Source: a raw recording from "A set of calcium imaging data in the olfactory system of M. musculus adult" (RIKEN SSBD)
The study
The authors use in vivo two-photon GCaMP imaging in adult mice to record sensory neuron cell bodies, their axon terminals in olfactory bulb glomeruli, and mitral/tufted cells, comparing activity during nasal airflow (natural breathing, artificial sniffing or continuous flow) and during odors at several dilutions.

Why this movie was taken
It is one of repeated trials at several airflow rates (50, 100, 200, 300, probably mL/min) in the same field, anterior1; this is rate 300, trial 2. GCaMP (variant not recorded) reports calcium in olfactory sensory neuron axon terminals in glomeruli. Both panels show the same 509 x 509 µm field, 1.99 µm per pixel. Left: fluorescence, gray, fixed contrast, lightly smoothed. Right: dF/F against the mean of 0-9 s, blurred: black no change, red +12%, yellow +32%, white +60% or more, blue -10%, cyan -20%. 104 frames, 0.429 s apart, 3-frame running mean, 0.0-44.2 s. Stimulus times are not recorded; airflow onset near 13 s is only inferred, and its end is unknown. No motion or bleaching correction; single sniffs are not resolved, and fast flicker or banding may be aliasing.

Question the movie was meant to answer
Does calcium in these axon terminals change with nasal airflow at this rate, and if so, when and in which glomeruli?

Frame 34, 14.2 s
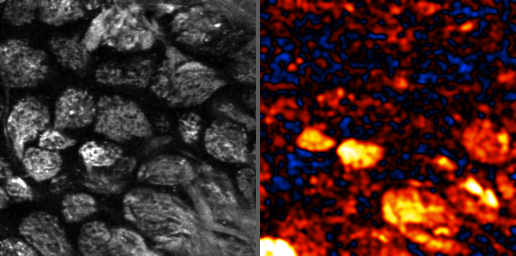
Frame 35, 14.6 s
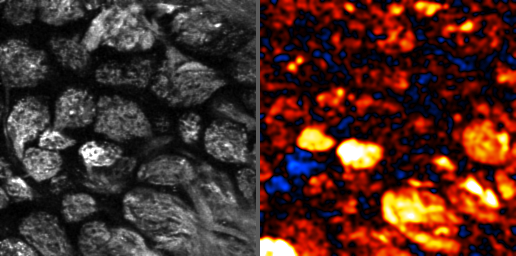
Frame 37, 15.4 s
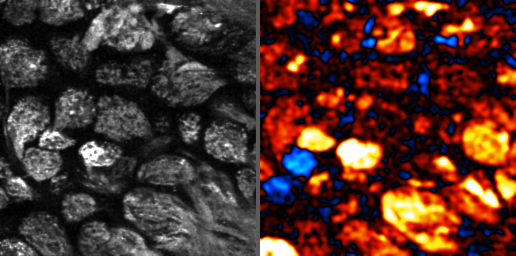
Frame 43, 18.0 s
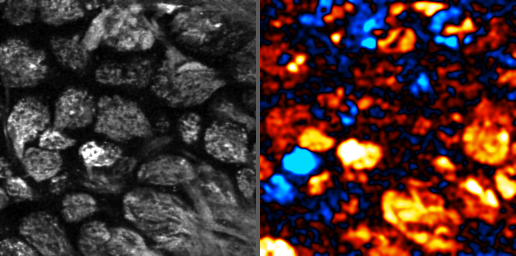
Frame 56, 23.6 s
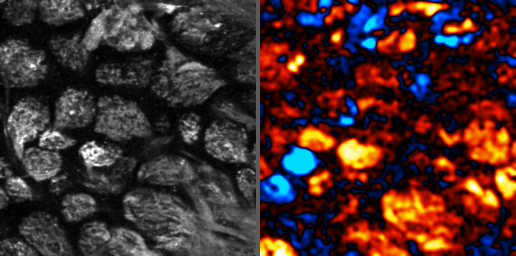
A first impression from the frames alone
Two whole axon populations lose terminal calcium during the driven period. The frames show a decrease that deepens from about 14.6 s, fills both outlines and holds near -25% in the upper and -17% in the lower, while the adjacent small oval glomerulus rises. Sensory axons are usually described as gaining calcium or staying flat with airflow. Interneuron GABA or dopamine acting on terminals, and inhibition of receptor neurons in the nose, are known ways to lower it. I infer that these axons fire tonically at rest and that flow either silences them or evokes presynaptic inhibition. The notes report the same sign in repeat trials.

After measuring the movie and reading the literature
Airflow dims two smell-nerve clusters while neighbours brighten
In one imaged field, two of 37 outlined patches of smell-nerve endings clearly dimmed in all three recordings at the fastest airflow while eight brightened, and the dimming built up and faded more slowly than the brightening, for a reason not yet known.

No available test separates the nose from the bulb as the site of this effect: filtered air, imaging of the matching cell bodies, receptor block and a calcium-independent reference are all missing. What follows is a well-supported observation in one field with an open cause.

Sensory neurons with the same odorant receptor converge on the same glomeruli, so a glomerulus that changes as a unit usually reports one receptor's neurons. When nasal airflow starts (about 13.7 s, inferred), 8 of 37 outlined segments brighten clearly in all three rate-300 trials, and 2 of 37 dim clearly, the two the reader named. Net of controls, the upper falls 37% and the lower 26% in hand-drawn outlines, or 27% and 25% in wider automatic outlines, while the oval touching the upper one rises 36%. Outlines do not move and all brightness classes of the upper dim. Its texture correlation falls somewhat more than in non-responders, so a minor focus contribution cannot be set to zero.

The sign repeats in 6 of 6 movies and depth ranks with flow rate, but each lower rate was seen once, and rate 50 is marginal above drift. One further segment falls weakly, and smaller patches dip too, so 'two' counts only clear cases. The lower glomerulus is partly clipped.

The decrease starts near the time of excitation but takes about 4-8 s to develop at rate 300, and recovers with a time constant near 4 s, against about 1 s for excited glomeruli. The running mean cannot produce this. I first took the slowness and the persistence at rate 100 as favouring the nose. A direct test went against that: local excitation, slowly integrated with one gain for all movies, explains 93% of both traces, although it underpredicts the upper glomerulus at rate 100. Slow presynaptic inhibition is therefore a close rival (about 40%) to reduced firing at the nose (about 50%), and the latter could come from a ligand being cleared rather than from flow itself. Calcium and resting firing are inferred.

If peripheral, some receptor populations would report flow by falling silent. OSN decreases are already known for odors (PMC7335155); glomerulus-specific resting activity, partly airflow-driven, is known (PMC13116878). What remains new in what I could open is a repeated, rate-ranked decrease to airflow in sensory terminals. The probable source paper and the main airflow papers could not be opened, so absence from print is not established.

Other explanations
1. Presynaptic inhibition (GABA-B or D2) of terminals, about 40% (raised from 35). For: slow low-pass of measured excitation fits with R2 0.93; similar onset. Against: only 2 of 37 segments fall clearly while the equally adjacent crescent does not; the fit underpredicts the upper at rate 100 (-11 vs -16%); PMC7335155 states GABA-B reduction is largely intraglomerular. Excited glomeruli outside the field cannot be excluded.
2. Motion, axial shift or tissue deformation, about 4%. Against: shift <=0.1 px, outlines unchanged, non-responders unaffected. For: lower texture correlation in the upper glomerulus. It may explain top-edge patches.
3. Blood absorption or pH effect on GCaMP, about 5%. Against: confined to glomerular outlines. Not tested.
4. Bleaching, whole-field drift or display, about 1%. Against: recovery, opposite-sign neighbours, control correction. Drift matters at rate 50.

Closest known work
Nearest opened: PMC7335155 (passages): mouse OSN axon glomeruli and cell bodies; inhibitory responses to odors were more easily detected in glomeruli. Same: OSN decreases. Differs: odor, not airflow. Left as new: a repeated, rate-ranked decrease to airflow, in 2 of 37 segments of one field. Works it cites, Inagaki et al. 'Widespread inhibition, antagonism, and synergy in mouse olfactory sensory neurons in vivo' (not read) and Xu et al. (PMC7744432, tried, not open), may be nearer.
PMC13116878 (opened, passages): glomerulus-specific basal activity, partly from endogenous and airflow-evoked OSN spiking; some glomeruli slightly rise or fall during air/odor manipulations; cites airflow responses in about 50% of OSN glomeruli. Differs: mixed labelling, awake, long manipulations.
PMC6597857 (opened, passages): clean-air inhalation suppresses some tufted cells. Differs: postsynaptic.
PMC7378796 (opened, passages): OSN sniff-locking; no sustained decrease in passages read.
PMC12506969 (opened, passages): airflow discrimination, bulb inhibitory network.
PMC9352350 (opened, passages): odor sensitivities of glomeruli; no OSN suppression in passages read.
PMC6596515, PMC4299258, PMC2227320: tried, not open.

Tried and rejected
Lateral drift, bleaching, global drift, clipping, gamma and bright-pixel selection: measured, insufficient. The 3-frame running mean spreads an event over at most 0.86 s, so it cannot create lags of several seconds but does blur onset order. The stored projection, blur and colour scale are not the cause: all values come from the gray panel, but it is 8-bit, fixed-contrast and lightly smoothed, so raw photon counts and offset are unknown. Withdrawn: 'depth dissociates from local excitation' (contradicted by). Baseline correlation of the two glomeruli varies from -0.35 to 0.65: no conclusion. The oval's exponential plateau fit was not useful. Top-edge decreases rejected as ambiguous.

